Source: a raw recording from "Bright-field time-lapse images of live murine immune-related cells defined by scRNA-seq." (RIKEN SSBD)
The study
The depositors filmed single live mouse cells without labels, then isolated each with an automated cell picker and assigned its type by single-cell RNA sequencing. One set covers three cell lines (T cell, leukemia, hematopoietic progenitor), apparently imaged as a mixture (inferred from the file name); another covers primary blood CD4+ T, CD8+ T and B cells.

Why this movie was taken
It is one of many recordings pairing a cell's appearance over time with its sequenced type. This cell was assigned to the hematopoietic progenitor line. Greyscale bright field, one focal plane, 20x objective (Nikon Ti2-E); brightness is optical contrast and depends on focus, not a reporter. 30 frames, 1 min apart, 0 to 29 min. The field is 32 x 32 µm, enlarged 4x to 0.08 µm per pixel, with fixed contrast and no frames dropped or averaged. The crop appears re-centred on the cell in each frame (inferred), so travel across the dish cannot be read. No treatment, stimulus or control is recorded; medium, temperature and substrate are unknown. The movie was not chosen for any event and may be uneventful.

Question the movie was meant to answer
What do the outline, surface and internal texture of this cell look like over 29 min, and do they change?

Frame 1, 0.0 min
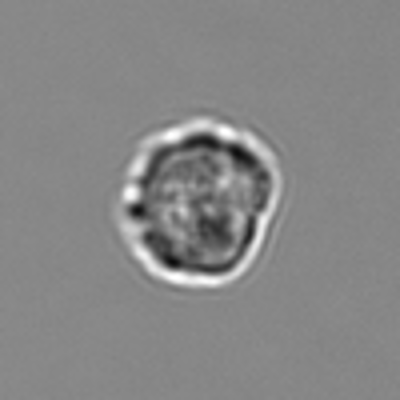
A single mouse hematopoietic progenitor-line cell sits alone here, rounded and about 12 to 13 µm across, without a long protrusion or a division furrow. Cells of this kind are immature blood precursors: a large nucleus fills much of the volume, a cytoplasmic shell holds mitochondria and vesicles, and an actomyosin cortex under the membrane sets the outline. In blood cells generally, cortical tension pulls the cell toward a sphere, while local actin assembly, or brief detachment of membrane from cortex, pushes out ruffles and blebs that come and go within a minute or so.

This cell's cortex is not uniformly tense at the start. The outline is gently lobed, with a shallow shoulder on one flank and a compact bright-and-dark spot on the opposite edge, probably a small surface fold, bleb or granule. The sharp, continuous boundary and the lack of gross swelling or fragmentation suggest an intact cell. The interior is grainy, consistent with organelles over and around a nucleus, although without a label I cannot place the nuclear border.

No stimulus is recorded, so the movie probes spontaneous behaviour: whether those surface lobes and that internal texture persist or remodel over 29 min. One-minute sampling may miss the fastest movements.

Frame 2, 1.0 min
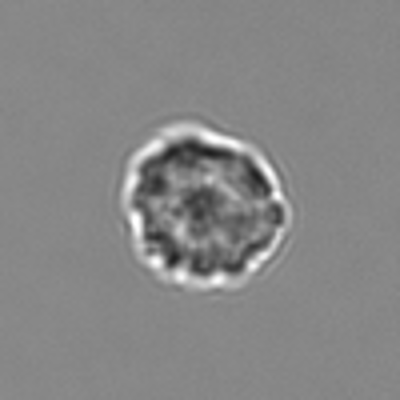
The progenitor is actively reshaping its surface while keeping its overall size, so its cortex turns over, or the cell rolls, within a minute. The margin that was smooth at the start is now scalloped into a row of bumps roughly 1 µm across. The compact spot on the neighbouring edge is no longer recognisable, and the shallow shoulder on the opposite flank has given way to a small rounded knob. Small bumps of this kind probably reflect local actin-driven ruffling or short-lived blebs where the membrane briefly lifts from the cortex; bright field cannot separate the two.

The internal grain has also rearranged so much that I cannot match individual granules between frames. Organelle movement could contribute, but a loosely attached round cell can also rotate, carrying new surface and cytoplasm into the focal plane. A slight focus change would add to this. The boundary remains continuous, which argues against lysis, and no polarised front has formed.

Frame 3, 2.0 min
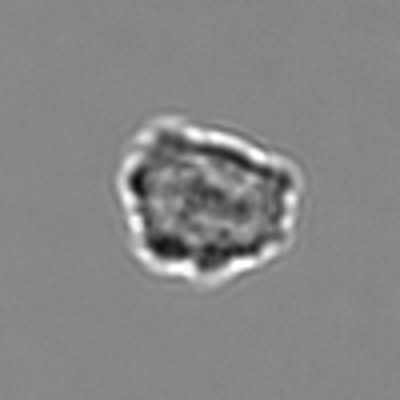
The progenitor now deforms as a whole: its nearly round outline has become angular and slightly elongated, with a long, straightened flank between two blunt corners. The row of micron-scale scallops and the small knob seen a minute ago are gone. In their place are fewer, broader lobes about 2 to 3 µm wide, including one at an end of the flattened flank with a fainter edge, perhaps because it is thin or partly out of focus.

Local cortical contraction probably flattens some stretches while cytoplasm or actin assembly pushes weaker ones outward. Tumbling of an already irregular cell could contribute, but simple rotation of a rigid sphere no longer fits. Dark material now borders the two longer sides; this may be thicker, folded periphery rather than relocated organelles.

The cell's projected area grows by about 7 to 8% as the lobes push out, and its boundary remains closed. A cell that becomes slightly thinner out of plane while its lobes spread would show this without swelling, although one focal plane cannot measure volume. Several lobes point in different directions, so no single leading edge is established.

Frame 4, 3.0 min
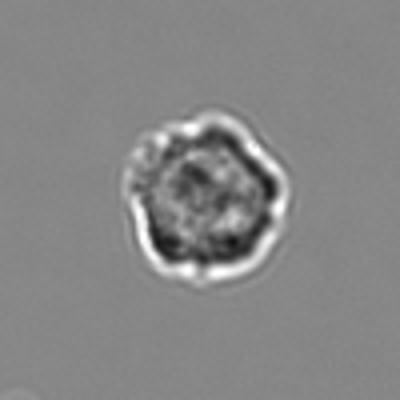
The progenitor draws in its long axis and returns to a compact, roughly five-sided outline, so the elongation of a minute ago was a passing deformation rather than the start of stable polarity. Regained cortical tension probably rounds it up, though a slight tilt could also shorten its profile.

The faint-edged lobe at one corner has become a broader, ruffled patch about 3 to 4 µm across, beaded at its margin and paler than the rest of the periphery. This suggests a thin, folded sheet of actin-rich membrane, or a cluster of small blebs. The bump on the opposite side has shrunk to a small nub in roughly the same place. If these are the same features, the cell did not tumble far, and local remodelling gains support over rolling.

A rounded central region about 8 to 9 µm wide now stands out, with dark internal patches; it is plausibly the nucleus with nucleoli or dense chromatin, but overlying organelles could look similar.

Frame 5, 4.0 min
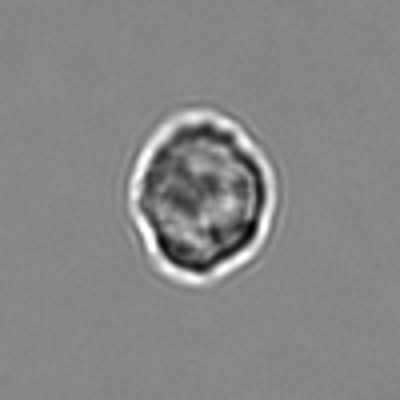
The progenitor pulls its ruffled corner back into the cell body within a minute, leaving a nearly continuous, smooth margin where the thin, beaded patch had been. That gives the protrusion a life of only a couple of minutes, as expected for a ruffle or a bleb cluster; in other blebbing cells a bleb grows for 10 to 30 s and is drawn back over 1 to 2 min by a re-formed, contracting cortex (PMC4632591). The nub and notches elsewhere have also smoothed out, leaving shallow flattened stretches and a blunt lower end.

The cell is now oval, about 1.5 to 2 µm narrower but about as long as before, and its projected area falls by about 9%. Losing the patch accounts for much of this and need not mean volume loss. A tilt that moved the patch out of the focal plane could look similar.

The rounded central region persists, and its dark patches keep much of their arrangement from a minute ago, turned in plane by roughly 20°. This supports a nucleus, with organelles over and around it, that holds together as a unit and turns slightly while the surface remodels much faster around it.

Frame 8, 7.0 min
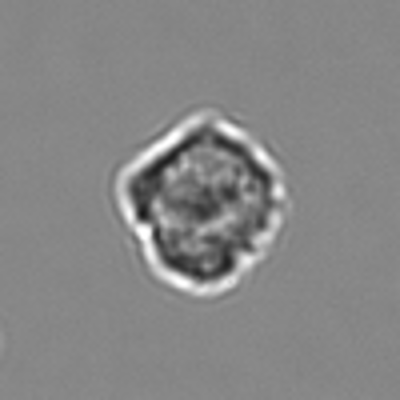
The progenitor is cycling through protrusion and retraction at several sites while keeping one overall orientation. A pointed corner pushes out of one flank by 5 min, is gone at 6 min, and at 7 min a broader one stands there, filled with dark cytoplasm or folded periphery and bounded by straight edges. The end opposite the blunt one, rounded at 6 min, also sharpens to a point by 7 min. Straight edges between corners suggest cortex under tension between outward-pushing sites. The opposite flank fades at its edge at 6 min and is beaded by 7 min, probably fresh ruffles or small blebs.

The blunt end persists throughout, set off by indentations that shift and deepen. The interior is far steadier than the surface: a dark central patch with a paler arc beside it keeps its place from 4 to 7 min, so the surface changes here are local remodelling and not tumbling. The indentations are shallow and the central region remains single, so I would not call them a cleavage furrow.

The profile has widened by about 2 µm and lengthened by under 1 µm since 4 min, about 13% more area. The new corners, the ruffled flank and some thinning out of plane could explain this without swelling. Protrusions on several sides argue against a settled front.

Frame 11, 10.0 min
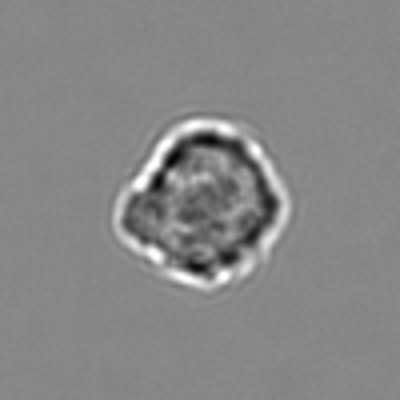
The progenitor keeps shifting its protrusions around the periphery, now replacing small, brief ones with a broader lobe. On the flank that was ruffled at 7 min, a pointed nub about 1 µm long appears at 8 min. A similar nub sits about 3 µm further along at 9 min, and by 10 min only a blunt corner remains. The interior pattern, still recognisable from 7 to 9 min, rocks by some 10 to 15° between these frames, at 9 min in the opposite sense to the nub's shift. The cell's turning therefore did not carry the nub; it slid along the cortex or a second one replaced it. By 10 min the interior pattern can no longer be followed.

On the opposite flank, the corner seen at 7 min draws in and its edge blurs at 8 min. A smooth shoulder forms at 9 min, then becomes a rounded lobe about 5 µm across its base, bounded by notches. Its grainy interior suggests cytoplasm entered it, probably pushed by cortical contraction elsewhere, with or without actin assembly.

The pointed end rounds off by 8 min, shortening the profile by just over 1 µm, and the blunt end becomes a shallow point by 10 min with little further change in size. This fits redistribution better than swelling. The central region remains single, though its edge is less distinct.

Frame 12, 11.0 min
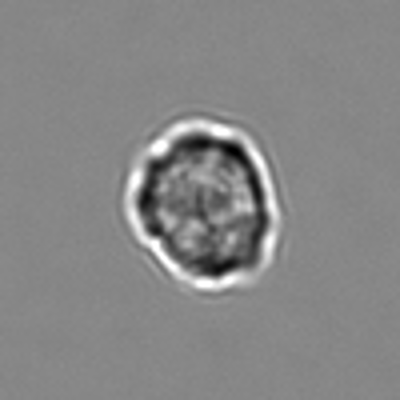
The progenitor draws its large lobe back toward the body within a minute, giving that protrusion a life of about 2 min from shoulder to retraction. One bounding notch remains in nearly the same place, but the flank above it is now only a shallow bulge, with a dark peripheral band where the lobe's grainy cytoplasm had been. This fits an actin cortex re-forming under the lobe and contracting, which would push cytoplasm back inward, though a tilt could mimic part of it.

The blunt corner opposite has also largely flattened into a smooth flank, while a rounded, faint-edged bulge fills out beside the blunt end, probably the next weak or protruding site. The profile narrows by about 2 µm at nearly constant length, returning to an oval like that at 4 min. The cell may have become taller out of plane, so volume loss is not implied. Internal dark patches rearrange again, without a cleavage furrow.

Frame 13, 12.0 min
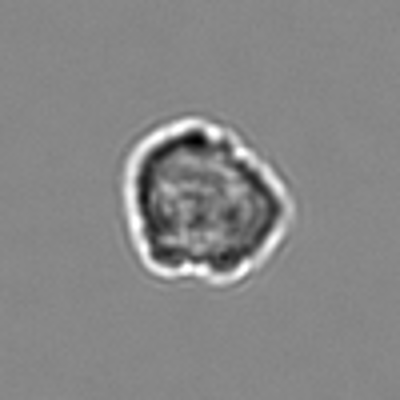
The progenitor swaps protruding sites again. The flank that was smooth at 11 min now comes to a broad, nearly right-angled corner between two straight edges, and the faint bulge beside the blunt end is no longer distinct. The oblique stretch on the other side of that end has filled out into a rounded lobe, leaving a notch about 0.5 µm deep between two shallow lobes. The flank next to the new corner has become beaded, probably with small ruffles or blebs, while the flank opposite has lost its indentations.

Cytoplasm pushed toward a few yielding sites by contraction elsewhere would explain this. The profile widens by just over 1 µm with little change in length, so redistribution or flattening is enough to explain it. With so many features changing within a minute, and an interior pattern that does not match that at 11 min, partial rotation is harder to exclude than at 7 min.

The notch is one-sided and shallow, which argues against a cleavage furrow. Fine arcs near the corner may be diffraction, so I would not read them as a nuclear envelope.

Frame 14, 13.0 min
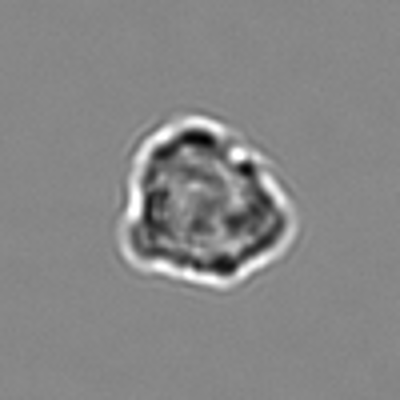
The progenitor pushes out a new rounded lobe, about 4 µm across, beside the blunt end while the adjoining flank sinks inward, turning its outline roughly triangular. The one-sided notch of a minute ago has filled into a nearly straight edge, further evidence that it was not a furrow. Cortical contraction along the indented flank probably drove cytoplasm into a weaker neighbouring stretch, with or without local actin assembly. The lobe's softer edge suggests it is thinner or at another height.

The opposite corner persists but is blunter. On the beaded flank beside it, the small bumps give way to one compact bright-and-dark spot just inside a faint outer edge, probably a membrane fold or a small bleb over the cortex, though a granule could look similar.

Two dark internal patches stay in nearly the same places, as does the corner, so substantial rotation now looks less likely than it did at 12 min. The profile widens by under 1 µm, which needs no swelling.

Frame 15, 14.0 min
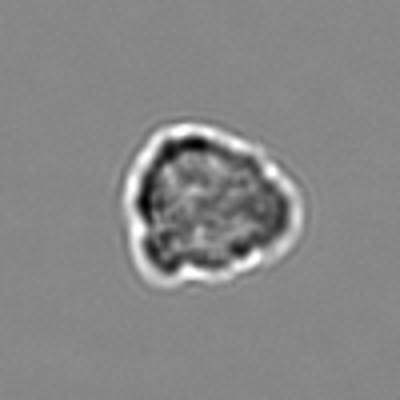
The progenitor keeps its two protruding sites for another minute while the whole cell appears to turn by about 20° in plane. The corner that appeared at 12 min has rounded into a broad lobe about 7 µm across its base, so this site has already outlasted most earlier protrusions. The lobe beside the blunt end has swung toward that end and narrowed, with notches now on both sides. Both lobes move in the same sense around the cell, the outlines at 13 and 14 min agree much better once that turn is allowed for, and the interior pattern gives the same turn, though less firmly.

Local remodelling continues on top of the turn. The stretch between the lobes has flattened, and the flank that sank inward at 13 min has bulged back out, so contraction has probably shifted toward the blunt end, pushing cytoplasm into both lobes. Part of the broad lobe's margin is faint, perhaps because it is thin or at another height.

The compact spot just inside the edge has gone, which favours a transient fold or bleb over a granule, though a granule could have left focus. The dark cap opposite the blunt end persists. Overall dimensions change by less than 1 µm, with no sign of swelling.

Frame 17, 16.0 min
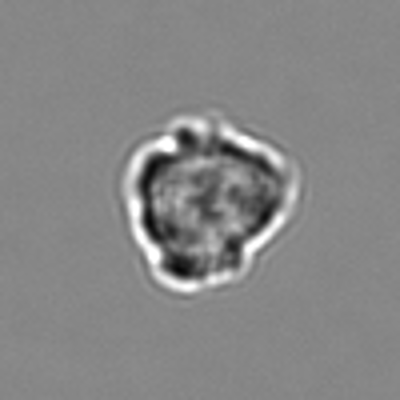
The progenitor keeps its two side lobes at 15 min, then turns as a whole by about 25 to 30° in plane by 16 min while protruding at both ends. The broad side lobe first squares off and juts further between notches at 15 min, then draws back to a faint-edged corner by 16 min. Traceable since 12 min, this site is among the longest-lived so far. Turned back by that angle, the cell at 16 min lines up with itself at 12 and 15 min in both outline and interior pattern, so the corner and the lower lobe were partly carried around the cell's centre.

Other changes are local. The flattened blunt end pushes out a small bump at 15 min, and by 16 min it and the neighbouring lobe have apparently merged into one broad lobe, 7 to 8 µm across its base, with dark contents. The opposite end dips at 15 min, then extrudes a knob 2 to 3 µm wide, probably a bleb or ruffle driven by pressure from contracting flanks. Its faint rim is probably out of focus, since nothing spills out.

Notches now face each other across the broad lobe, but they set off only a shallow end and the central region remains single, so I see no convincing cleavage furrow. Length grows about 1 µm at nearly constant width, which redistribution and the turn can explain.

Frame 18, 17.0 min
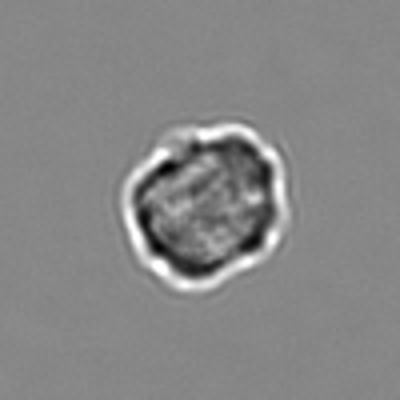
The progenitor pulls both end protrusions back toward the body and becomes compact again, as if tension has risen around much of its cortex. The broad lobe, barely a minute or two old in its merged form, has flattened into a blunt corner. The facing notches beside it have largely gone without any partition forming, so they were not a cleavage furrow.

At the opposite end, the knob's dark contents have disappeared, leaving a pale, faint-edged patch in nearly the same place. This is probably a collapsing bleb or a thin membrane fold, although a shift out of focus could look similar. Beside it a smooth lobe 4 to 5 µm across has pushed out, while the long-lived side corner has given way to a shallowly scalloped flank.

The profile is only about 0.6 µm smaller in both directions, and its area falls by about 3%. Losing the protrusions explains that without volume loss: the cell has become smoother more than smaller. The interior grain is too rearranged to match, so partial rotation remains possible.

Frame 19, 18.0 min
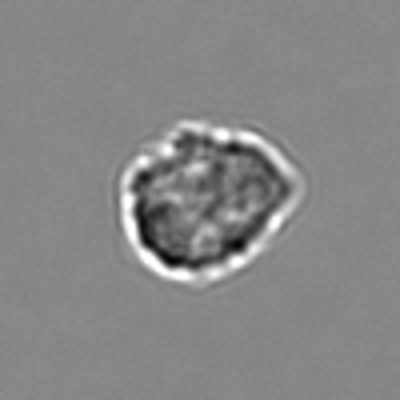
The progenitor breaks out of its compact state by pushing one flank into a pointed corner, giving it a teardrop profile. The corner rises from the flank that was shallowly scalloped a minute ago, close to where the long-lived side corner had been, so that stretch of cortex may be prone to yielding again. Two nearly straight edges converge on its faint tip, and the smooth lobe of 17 min has been absorbed into one of them. Tension along these edges, with actin assembly or cytoplasmic pressure at the tip, probably produces this shape.

The pale patch nearby now holds dark contents again in a lobe 2 to 3 µm wide, flanked by small beads. It was therefore probably not simply a collapsing bleb, as I suggested, though refocusing or a new ruffle could look the same.

The cell lengthens by about 1.5 µm toward the corner while its other dimension barely changes, which needs no swelling. The flank opposite the corner is smooth and rounded, resembling brief polarity, but one frame cannot establish a lasting front.

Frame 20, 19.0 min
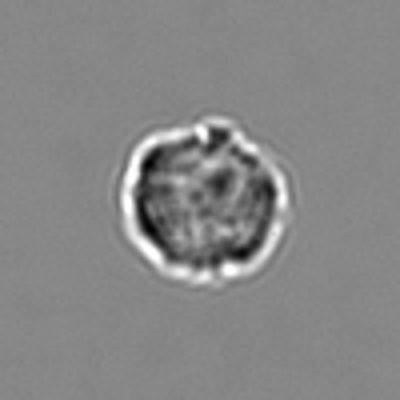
The progenitor rounds up within a minute by drawing in its pointed corner, so the teardrop shape at 18 min was not the start of lasting polarity. A smooth, curved flank replaces the two converging edges, and the cell shortens by about 1.5 µm along that axis, leaving it nearly circular. Contraction of a re-formed cortex probably pushed the tip's cytoplasm back into the body. The projected area falls by only 1 to 2%, so the tip's material appears to be shared out around the profile, with little thickening needed.

Rounding is incomplete. The dark-filled lobe survives as a compact knob 2 to 3 µm wide, pinched at its base and about 2 µm nearer the site of the lost corner, while the beads beside it have smoothed away. The interior pattern and the outline both fit a whole-cell turn of roughly 20 to 30° in the same sense, enough to carry the knob that far, so it need not have slid or been replaced. Small scallops appear on the margin opposite the knob, probably fresh ruffles or blebs.

A dark patch about 2 µm across now stands out centrally. It could be a nucleolus or an overlying organelle brought into focus.

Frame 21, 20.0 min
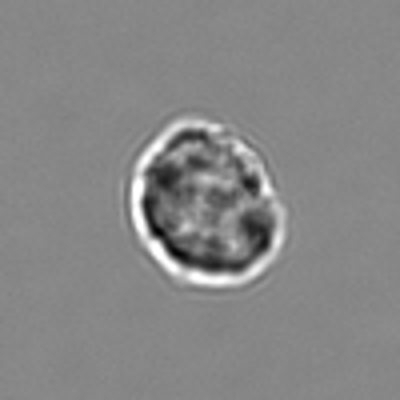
The progenitor loses its near-circular form within a minute, flattening the flank beside the knob and becoming an oblique oval. The dark-filled knob has gone, leaving a faint stretch of margin at its former site. The adjoining flank has straightened into a pale, beaded band, probably membrane gathered into small folds or ruffles as the cortex beneath contracts and takes the knob back in. Beyond a shallow notch at the end of this band, a broad lobe about 4 to 5 µm across holds dark material behind a softer edge, so cytoplasm has probably been pushed into it.

The scallops on the margin opposite the knob have smoothed away, so they lasted no more than a minute or two. The profile narrows by about 1 µm at nearly constant length, which thickening out of plane could explain without volume loss. The central dark patch is no longer distinct, making it a poor nucleolar landmark and leaving partial rotation possible. The notch is one-sided, so it does not suggest division.

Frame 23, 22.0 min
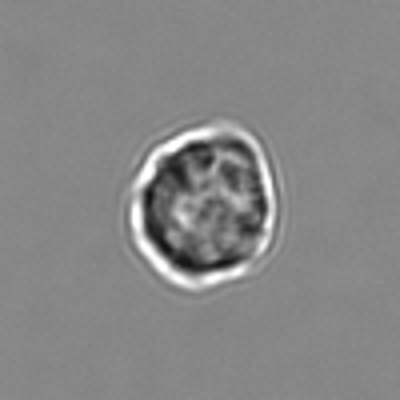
The progenitor clears one set of surface folds, draws into its most compact profile so far, and then turns as a whole. By 21 min the pale, beaded band has become a continuous, smooth flank and the dark-filled lobe beyond it has been absorbed, while the interior pattern and most of the outline hold their place. The beads therefore lasted only a minute or two, fitting gathered membrane that flattened out or was taken back onto a re-formed cortex. Meanwhile a dark-filled lobe about 4 µm wide rises between shallow notches at the nearby end.

By 22 min a smoother, broader dome stands alongside, over part of the former beaded flank. Outline and interior both fit a turn of about 20° in that direction, so the dome is probably the same lobe carried round and broadened, and the blunt corner at the opposite end is partly the old outline turned.

The projected area at 21 min is about 15% below that at 19 min and recovers only slightly by 22 min. A cortex tightening around the whole cell and thickening it out of plane would do this; a focus change or some loss of volume cannot be excluded. The smooth flank opposite the band keeps its dark border throughout.

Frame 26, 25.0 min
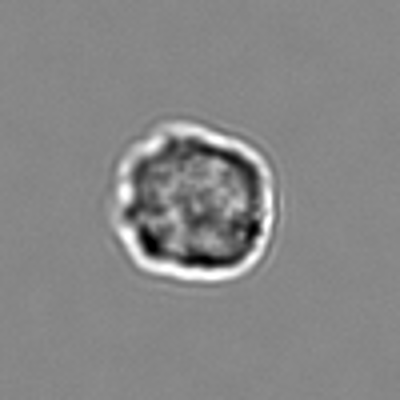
The progenitor breaks its smoothest flank into a cluster of small protrusions, then smooths it again within two to three minutes. At 23 min about 8 µm of margin that was continuous a minute earlier is scalloped and faint-edged, while two dark-filled lobes 2 to 3 µm wide bulge on the opposite side, separated by a bright notch. Many sites yielding together suggests that cortical attachment or tension loosened over long stretches, giving blebs or ruffles. By 24 min the bumps are finer and lower, and by 25 min a continuous margin with a dark border has returned, as if cortex had re-formed beneath the membrane.

The notch between the opposite lobes stays in nearly the same place from 23 to 25 min, favouring local remodelling over rolling. A rounded central region about 7 µm wide, plausibly the nucleus, stands out at 23 min, then loses its edge. At 25 min the closed outline is about 1.5 µm wider and 0.7 µm shorter than at 22 min, with about 8% more area, which partly undoes the compaction of 21 min. The recovered margin argues that this blebbing was reversible and not a step toward death.

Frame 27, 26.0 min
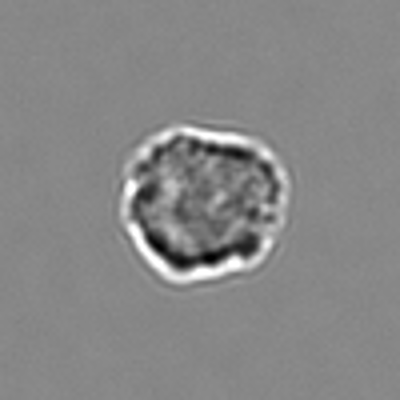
The progenitor loosens a smooth flank again, so the cortical recovery at 25 min did not last. On the side facing the notched margin, the continuous dark border breaks up and the edge fades as this flank bulges outward. Two dark spots about 1 µm across now lie near it, probably small membrane folds or blebs, though granules could look similar. Next to the bulge, a shallow indentation sets off a dark-filled lobe, while the following stretch straightens toward a blunt corner. Contraction there probably pushes cytoplasm toward the weaker flank.

On the opposite margin, the notch smooths into a row of low bumps. A dark nub at the edge has gone, and a patch about 2 µm wide lies just inside, perhaps the same material drawn in.

The profile's length, width and area change little (area by no more than about 2%), so the bulge on one flank is roughly matched by drawing-in on the other and needs no swelling. The rearranged interior leaves partial rotation possible, and the indentation has no facing partner to suggest division.

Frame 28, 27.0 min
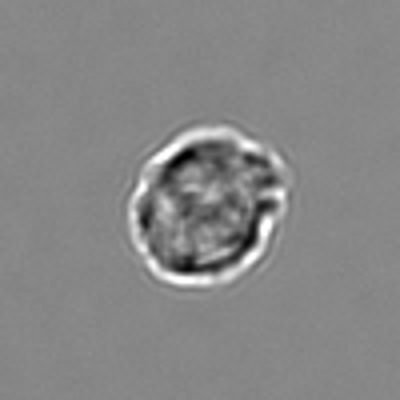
The progenitor confines its broad bulge to a smaller side lobe while rounding up the rest of its body. The flank next to the bulge, which held an indentation and dark-filled lobe at 26 min, is now a smooth, continuous edge with a dark inner border. Cortex there has probably re-formed and contracted, pushing cytoplasm toward the stretch still yielding. That site now stands out as a lobe 5 to 6 µm across its base, split by a bright cleft about 2 µm long into dark-filled parts, probably neighbouring blebs or a folded ruffle. The two dark spots at 26 min may have been its early folds, making granules less likely.

The blunt corner rounds off and the opposite margin keeps only shallow bumps. Width falls by about 0.9 µm and projected area by 6 to 7%, as the rounding body draws in. A rounded central region, plausibly the nucleus, is again distinct and single beside the lobe; the cleft stops short of it, so it is not a division furrow. The changed interior grain leaves partial rotation possible.

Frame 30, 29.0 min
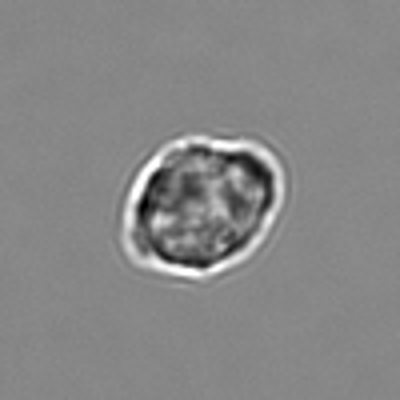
The progenitor takes its cleft side lobe back into the body and ends the movie elongated, with a fresh bulge at the opposite end. At 28 min the cleft is gone and the lobe is a shallow cap about 7 µm across its base, behind a deeper notch. By 29 min cap and notch have merged into a smooth, dark-bordered end beside a nearly straight flank, as if cortex re-formed and contracted there. The new bulge, about 3 µm wide, is paler than the dark border running behind it. That resembles a bleb lifting off the cortex, though a thin ruffle could look similar.

The profile goes from nearly round to an oblique oval of roughly 14 by 11 µm while its area falls by about 9%, to a value as small as at 21 min. Thickening out of plane could explain that without volume loss, though a focus change could contribute. The rearranged interior leaves partial rotation possible.

Over 29 min, then, this cell remodels its surface continually, its outline resembling itself for only a minute or two. Whole-cell turns of about 20 to 30° add to the apparent movement at times, but they do not account for the appearance and loss of lobes. The cell stays intact and shows no lasting front or cleavage furrow. Which molecules drive this cannot be read without labels.

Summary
This blood-precursor cell behaves as a pressurised body held by a contractile cortex. Where the cortex yields or actin probably pushes, the surface bulges; where cortex re-forms and contracts, it draws back. The cell starts gently lobed at 0 min, becomes scalloped by 1 min and angular at 2 min, then retracts a thin ruffled patch by 4 min. From 4 to 9 min corners, ruffles and nubs come and go around an interior that stays recognisable. A lobe fills by 10 min and retracts by 11 min. A side corner that appears at 12 min broadens by 14 min and lasts until about 16 min, partly carried round as the whole cell turns. The cell smooths at 17 min, forms a teardrop at 18 min and is nearly circular at 19 min. Beaded folds at 20 min smooth by 21 min, when the profile is about 15% smaller than at 19 min. A cluster of small protrusions at 23 min is gone by 25 min. A cleft lobe at 27 min is absorbed by 29 min, leaving an oval with a pale bulge.

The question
The movie answers the question clearly for outline and surface, and partly for internal texture. The outline changes continually between nearly round (19 min), five-cornered (7 min), two-lobed (14 min) and oval (20 and 29 min), staying roughly 11 to 15 µm across. Its edge moves by about 0.5 µm per minute, against 0.1 µm for a quiet T-line cell from the same study, so this is not imaging noise. Lobes, nubs and beads mostly last one to a few minutes, and smooth margins return (21, 25 min). Average projected area is about 8% lower after 20 min than before; thickening, focus or volume loss could cause that. The cell stays intact, without a lasting front or cleavage furrow.

The interior remains grainy and is steadier than the outline at times. Its pattern can be followed from 3 to 9 min, 12 to 13 min, 14 to 15 min and 20 to 21 min. In-plane turns of about 20 to 30° fit the interior and outline at 13 to 14, 15 to 16, 18 to 19 and 21 to 22 min. Elsewhere the pattern is lost within a minute, and I cannot separate organelle movement from tilting or focus change. The rounded central region (3, 23, 27 min) is only plausibly the nucleus.

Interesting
1. One flank protrudes repeatedly: a corner at 12 to 16 min and a pointed one nearby at 18 min. This could mark locally weak cortex or a weak polarity axis. Confidence is low, because the cell turns between these times and the turn at 17 min is not resolved. Surface-bound beads with labelled myosin would test it.

2. The projected area dips at about 4, 11, 21, 27 and 29 min, with larger, lobed states between. Cortical tension may rise and fall repeatedly, but these dips show no regular period beyond what random drift would give. Contractile pulses in other animal cells repeat every 1 to 3 min (PMC8982894), too fast for this sampling. Faster filming of many cells in three dimensions, with myosin inhibition, would test it.

3. The bulge at 29 min is paler than the dark border behind it, whereas many earlier lobes held dark contents. The cell may make both blebs, which start without F-actin (PMC3989058), and cytoplasm-filled, actin-driven lobes, or one type may change as it fills. Confidence is moderate for the difference, low for the cause. Membrane and F-actin labels imaged in three dimensions would distinguish them. Arp2/3 inhibition would help less cleanly, because partial loss of Arp2/3 activity itself triggers blebbing in T cells (PMC7028084).

